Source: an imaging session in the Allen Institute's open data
# One familiar picture holds half the interneurons in a patch of visual cortex on a plateau

A picture flashed for a quarter of a second might be expected to produce a brief burst of inhibition in visual cortex and little else. In this mouse, the larger effect was on the level of activity between flashes. While one particular photograph was being repeated, half of the recorded inhibitory neurons climbed for about four seconds to a plateau and stayed there, through flashes and gaps alike, until another photograph replaced it. The individual flashes of that photograph hardly moved them.

The mouse also supplied a natural comparison. It worked for 37 minutes and then quit, while still running in front of the same pictures. The plateau, most of the cells' preferences and their response to a change of picture survived. Here, late in training, the cells' responses depended far more on the recent pictures and on movement than on doing the task. A slow brightening, which began shortly before the mouse quit, hid any lasting shift in their overall firing.

## The circuit and the experiment

Cortical inhibition comes from several families of cells. From other work, parvalbumin (PV) cells inhibit the bodies of excitatory neurons, somatostatin (SST) cells inhibit their dendrites and other interneurons, and VIP cells mainly inhibit SST cells. Layer 1, just under the surface, has further types of its own.

This four-month-old male made the calcium indicator jGCaMP8s in inhibitory neurons of all families, so any family name given to a cell below is a guess from its behaviour. The Allen Institute imaged eight stacked planes of primary visual cortex, 0.4 mm wide and 41 to 305 µm deep, about 9.5 times a second. They held 607 usable cell bodies, not counting likely duplicates.

The mouse was in the last training stage of a change-detection task. One of eight familiar photographs, known here by their catalogue numbers, flashed for 250 ms every 750 ms, typically for a stretch of ten seconds. Licking when the picture changed earned water. Five minutes of grey screen came before and after the hour of flashes, and a short film ended the session.

While working, the mouse reported 117 of 163 changes (72%) and licked at about 9% of repeated flashes. It then reported none of the remaining 128 changes. It ran for 90% of the time before quitting and 79% afterwards.

Activity is given as a percentage above each cell's floor, the low level to which its fluorescence returns over a few minutes. A "point" is one percent of that floor.

## 1. Picture 62 sets a level that bridges the gaps

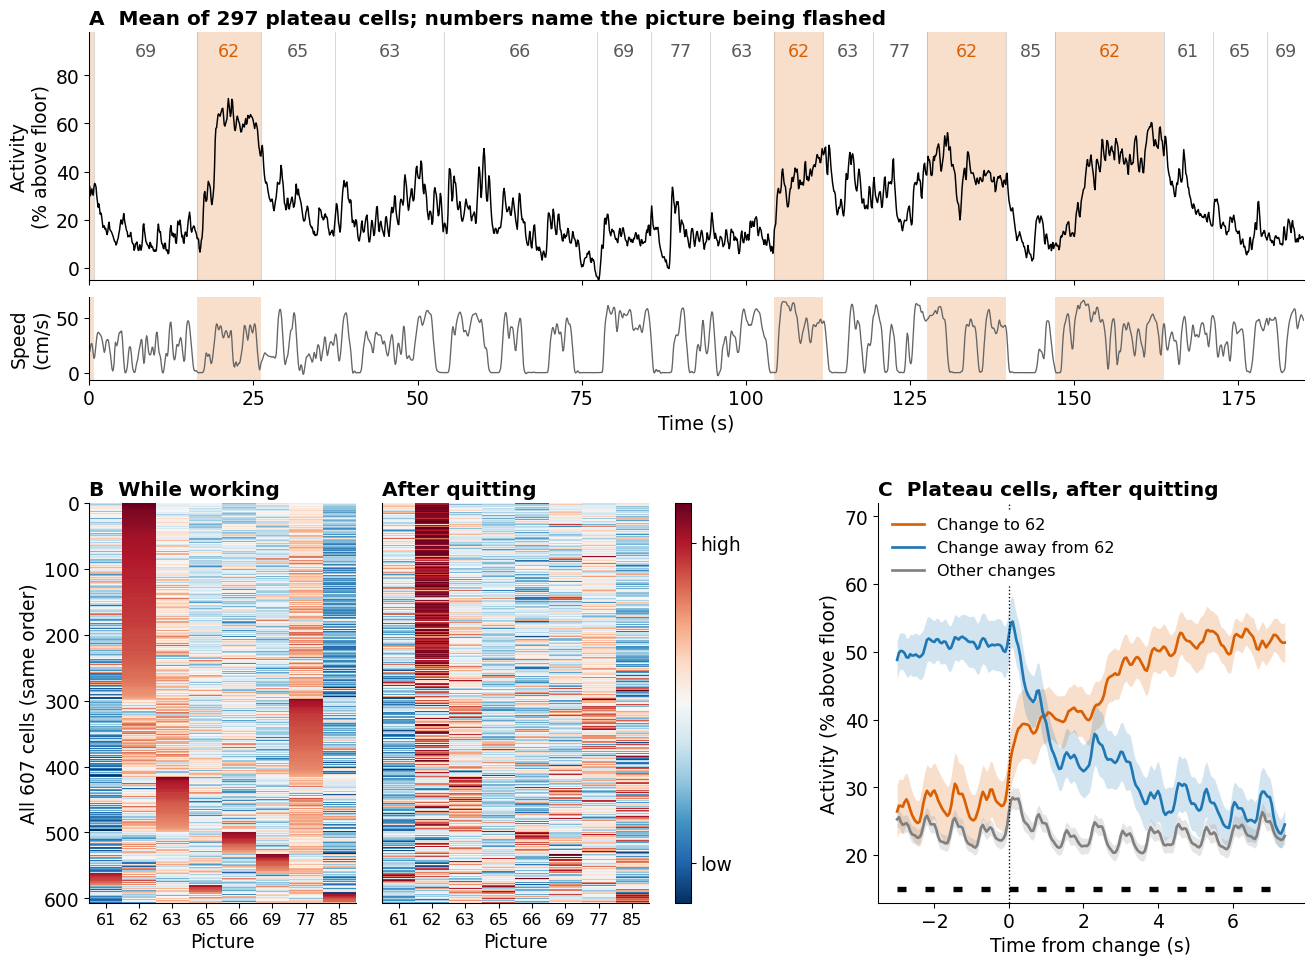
While the mouse worked, 297 cells (49%) were most active during stretches of picture 62. Late in the grey gap between flashes, these plateau cells sat 44% above their floor, against 22% for the other pictures. The period after quitting played no part in choosing them and gave the same answer, 50% against 25%. In that period 86% of them again ranked picture 62 first, and a stretch of picture 62 exceeded a stretch of another picture in 97% of comparisons.

Each flash of picture 62 added only about 3 points, half as much as a flash of picture 77. Judged by flash responses alone, the cells' favourite would have looked like a weak stimulus. The plateau was half built by the second or third flash and complete by about the sixth. It faded at a similar pace after the picture was replaced.

Running speed accounted for only about 2 points of the 25-point difference. The surrounding mesh of fibres rose too, but cell bodies rose 2.3 times as much, so they were not merely picking up background light. Plateau cells made up 58% of those at 162 µm and deeper, but only 22% in the top plane, in layer 1, where picture 63 was the commonest favourite.

One plausible mechanism is release from suppression. On a plain grey screen, plateau cells were 14–22% brighter than during the other seven pictures, and picture 62 raised them by a similar 16–19%. Most pictures may therefore hold these cells down, while picture 62 lets them recover. In other work, strong contrast suppresses VIP cells and drives SST cells (Millman et al., 2020, eLife), and VIP and PV responses grow over seconds of continued stimulation (Heintz et al., 2022, Nature Communications).

Release cannot be the whole explanation. Picture 61 evoked the smallest flash responses of all, yet produced no plateau. The deepest plateau cells had no preference for grey. My guess is that picture 62 also supplies excitation to this patch of cortex while recruiting little suppression. Neither the photographs nor eye measurements were available, so the responsible feature is unknown, and it could act partly through arousal or gaze.

## 2. Preferences drift slowly, with no clear jump at quitting

Nearly all cells (97%) held different sustained levels for different pictures, whereas 60% differed detectably in the size of their flash responses. A cell's profile of levels across the eight pictures was largely its own and largely kept. The median correlation between its working and post-quitting profiles was 0.84, against 0.34 between different cells. The favourite stayed the same in 61% of selective cells, but in only a third of those outside the plateau group.

What change there was grew with time. For equal samples, profiles from interleaved trials correlated at 0.92, and those from the first and second halves of the working period at 0.85. The second half matched the period after quitting at 0.83, and the first half matched it at 0.75. Crossing the moment of quitting thus cost about as much as an ordinary twenty minutes.

Some of the drift was shared. Picture 77 was the favourite of 118 cells during work and only 38 afterwards, and its decline began before the mouse quit. Picture 85 rose from 14 cells to 59, though such counts swing easily. Fixed wiring probably sets the main preference, while slow shifts in arousal or gaze could reorder the close contenders.

## 3. The upper 200 µm is rich in cells that prefer an empty screen

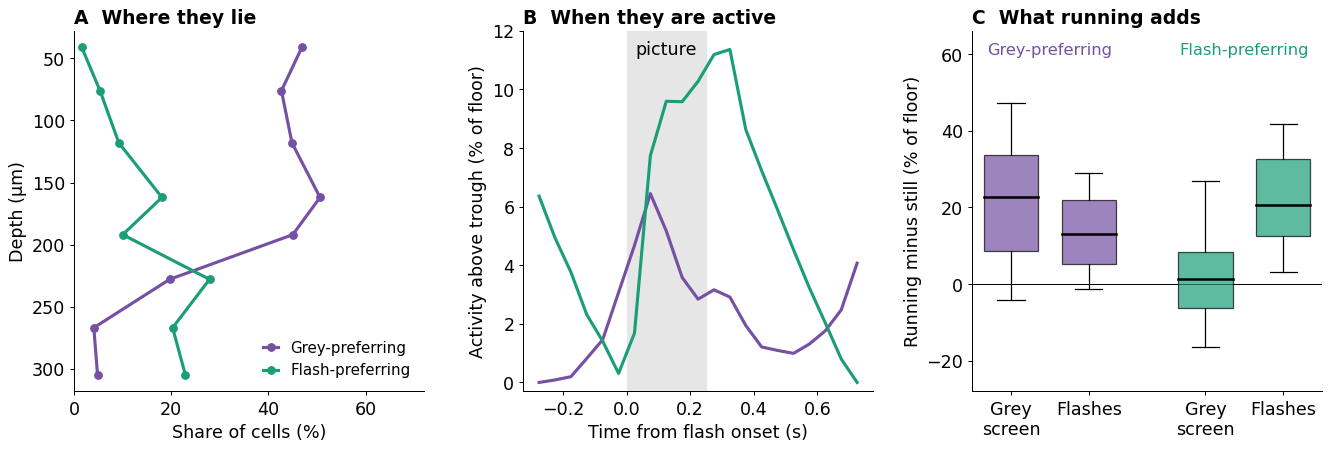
A third of the cells (198) were at least 15% brighter on the opening grey screen than in the first minutes of flashes, with the mouse running in both. Another 87 (14%) were at least 15% dimmer. These grey-preferring and flash-preferring cells are the ends of a continuum, but the difference lasted: on the grey screen an hour later, 88% and 79% of them leaned the same way.

Grey-preferring cells made up 46% of the population above 200 µm and only 4% below 250 µm. Flash-preferring cells went the other way, from 4% in the top two planes to 22% below 250 µm. Plateau cells overlapped both groups, making up 60% of the first and 23% of the second.

The groups also kept different time. Flash-preferring cells rose after the picture appeared, peaked just after it vanished and decayed through the gap. Grey-preferring cells began rising about 200 ms before the picture, peaked within about 100 ms of its onset and fell while it was still showing.

That early rise was twice as large during work as afterwards, 2.2 points against 1.1, which might suggest fading expectation. But the mouse's legs also followed the rhythm. It began braking before each flash, with speed swinging by 6.4 cm/s during work and 2.1 cm/s afterwards. On flashes where speed stayed steady, the rise was similar in the two periods, 1.9 and 1.6 points. About 1 point remained when the mouse stood still. The rise therefore needs neither the task nor running, although its growth during work cannot be separated from rhythmic running. It could simply be recovery from suppression by the previous flash.

VIP cells are known to ramp up between familiar pictures in this task (Garrett et al., 2020, eLife), and the Sncg family is suppressed by visual stimuli (Bugeon et al., 2022, Nature). Both are candidates for the grey-preferring group, and SST cells for the flash-preferring group. The two groups did not form a simple seesaw, however. Their fluctuations from one stretch of a picture to the next were weakly positively correlated (0.28).

## 4. Running lifts flash-preferring cells only when pictures are showing

After quitting, the mouse ran and paused freely and rarely licked, which exposed the effect of locomotion. During the flashes, running raised the activity of 78% of cells and lowered it in 7%. It also doubled the average flash response, from 1.6 to 3.5 points. Its effect on the sustained level grew steeply with depth, from a median of 2 points in the top plane to 35 points at 305 µm.

On the closing grey screen most of that gradient disappeared, and the two groups parted ways (panel C above). Running added a median of 20 points to flash-preferring cells during flashes but just 1 point on grey. Movement of the brain under the microscope should not depend on the screen, so it is a poor explanation for this pattern.

Grey-preferring cells responded to running on both screens, gaining 13 points during flashes and 23 on grey. That difference may reflect time, since their gain had already grown from 6 points to 20 by the last ten minutes of flashes.

Pakan et al. (2016, eLife) found that SST cells respond to locomotion mainly when there is visual stimulation, whereas most VIP and PV cells also respond in darkness. The flash-preferring cells probably inherit their running signal from visually driven excitatory neighbours. The grey-preferring cells may receive it more directly, through arousal-related inputs.

## 5. In the running mouse, a change doubles the response, reported or not

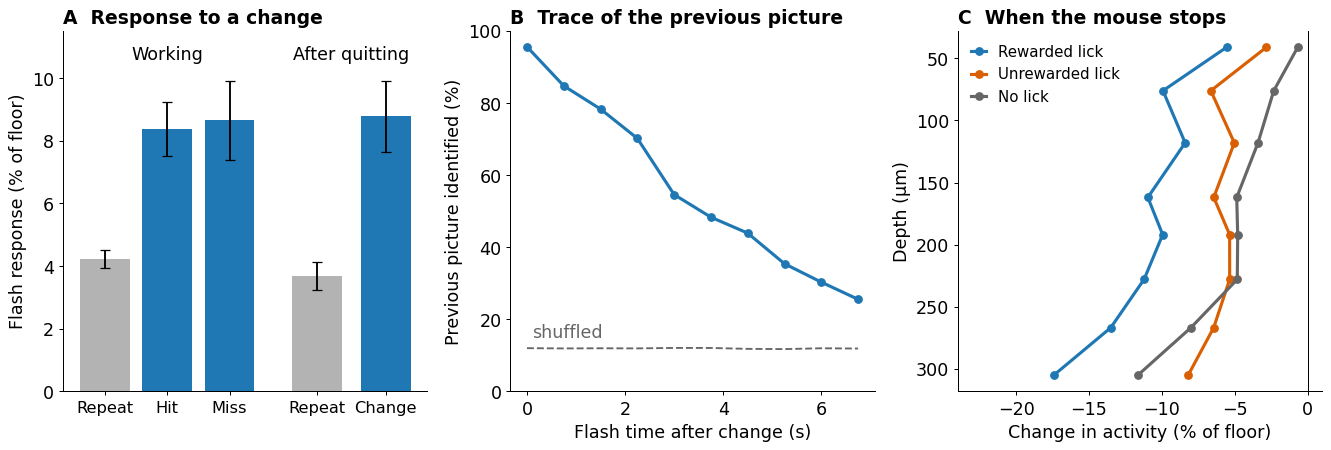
The first flash of a new picture raised the population by 8.4 points, against about 4 for later repeats of the same pictures. The extra response was reliable in 57% of cells and appeared in both superficial and deep planes.

It said little about the animal's decision. Reported changes evoked 8.4 points and missed ones 8.6, and no reliable difference emerged when picture and running speed were matched. A reward on the previous trial had no detectable effect, nor did the number of repeats before the change.

Movement mattered much more. After quitting, changes evoked 8.8 points while the mouse ran. The 21 that found it standing still evoked only 2.5, not clearly more than repeats.

Strongly driving pictures were not easier to detect. Picture 77 evoked the largest repeated-flash response and was reported only 30% of the time. Picture 61 evoked the smallest and was reported 95% of the time.

The likely source of the doubling is adaptation: inputs carrying the repeated picture weaken, and a new picture arrives through rested ones. Such a mechanism can support this task in models (Hu et al., 2021, PLoS Computational Biology). Because the signal survived quitting, the failure to respond probably arose further downstream.

## 6. The previous picture lingers for seconds in the cells' calcium

The population did not start afresh at a change. In held-out trials, its activity identified the previous picture 96% of the time during the first flash cycle of the new one. Accuracy was 55% three seconds later and still 26% after nearly seven seconds, against 12% by chance. The upcoming picture could not be identified, and the trace of the previous one was similar during work and afterwards.

The trace was mainly a carry-over, in that cells which had been high stayed high. After 1.5 seconds, plateau cells retained 39% of the previous picture's effect on their level, and flash-preferring cells 17%.

Slow clearance of calcium must contribute, both here and to the plateau's gradual rise, so this is not proof of a memory held in firing. In noisier estimates of firing, accuracy was near chance by 1.5 seconds. Yet the plateau cells' signal could fall quickly, losing about 20 points within 0.7 seconds when the mouse stopped to drink. That leaves room for a slow process in the circuit as well.

The mouse reported 20 of 21 changes away from picture 62, against 68% of other changes. A collapsing plateau might be a useful cue, but I noticed this after the fact among eight pictures, and it could be chance.

## 7. Stopping to drink briefly lowers inhibitory activity at every depth

On a successful trial the mouse nearly halted about 0.26 seconds after the change, before its first lick at about 0.47 seconds. Over the next second, 87% of cells dropped below their earlier level, by 11 points on average across the population. The dip was larger than the change response that preceded it.

Much of it needed no reward. Stops with an unrewarded lick ended sooner and lowered activity by 6 points, with a very similar pattern across cells (correlation 0.81). Stops without licking, which were more gradual and came mostly after quitting, lowered it by 5. Depth separated these cases (panel C above). The two deepest planes lost 10 points at a plain stop and 16 at a rewarded one. The top two planes barely noticed a plain stop, losing 2 points, but lost 8 at a rewarded one.

Deep cells thus seem to lose a drive tied to locomotion. Superficial cells may respond to the lick or the abruptness of the stop, although a small shift of the brain during licking could contribute. Just 18 cells reliably rose at rewarded stops, and 10 of them lay in the top plane, which held about a tenth of the sample.

The effects of stopping and of the picture roughly added. Plateau cells lost 20 points at a rewarded change away from picture 62, and 9 coming out of picture 85. When the mouse ran on through such changes, they lost 10 and gained 5.

## 8. A large late brightening is probably not extra firing

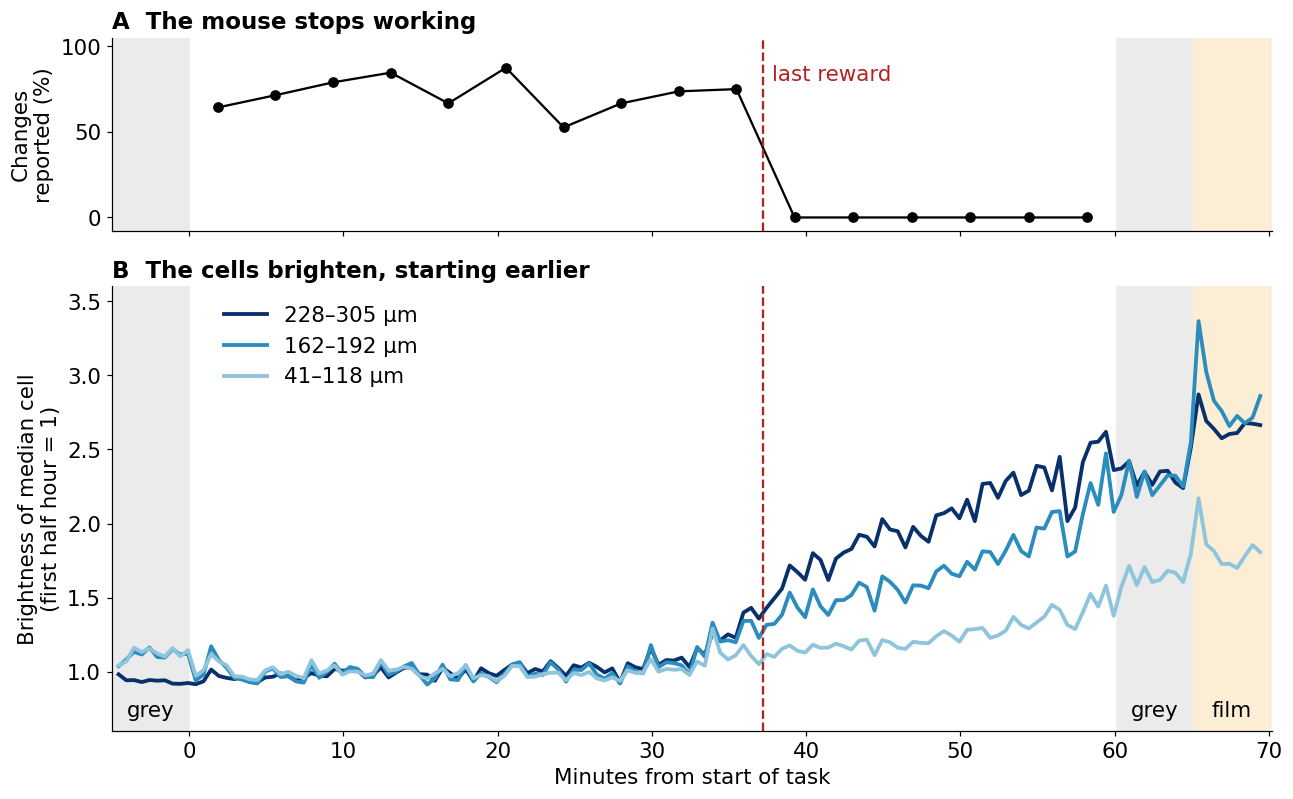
About half an hour into the task, several minutes before the last reward, the cells began to brighten steadily. In the task's last ten minutes, 91% were brighter than in its first half hour. The median cell was 1.4 times as bright in the upper three planes and 2.3 times as bright in the lower three. Without subtracting background light the factors were 1.2 and 1.6, and in the surrounding fibres only 1.1 and 1.3.

It is tempting to read this as inhibition mounting until the mouse gives up. Several observations argue against that. The floor rose nearly as much as the mean, and flash responses grew almost in proportion, as if each cell's signal had been multiplied. The quietest cells brightened about as much as active ones. In the deeper planes the effect formed weak patches, roughly 100 µm across, that continued from plane to plane. Running did not explain it, and focus shifted by no more than about 5 µm between start and end.

One explanation is that the tissue blurred the light less, which would favour deep cells, and cell bodies over background. The mouse drank 0.84 ml, so a change in tissue water is one guess. Neighbouring cells did differ widely, and a true rise in resting calcium cannot be excluded. Measuring activity against each cell's moving floor removes most of this drift from the findings above, at the price of hiding any very slow change in firing.

## What this session suggests

In this patch of one mouse's cortex, inhibitory activity had a fast part and a slow part. The fast part marked each flash and, during running, doubled at a change. The slow part was often several times larger, depended on which picture had been repeating and on running, and left a calcium trace that outlasted the picture by seconds. Both carried on after the animal stopped working.

If the slow part reflects sustained release of inhibitory transmitter, each new picture reaches a cortex whose excitability has been set by the last one. Whether that helps the mouse, and whether it comes from training or simply from how these photographs fall on this patch of the visual map, cannot be settled by one session.

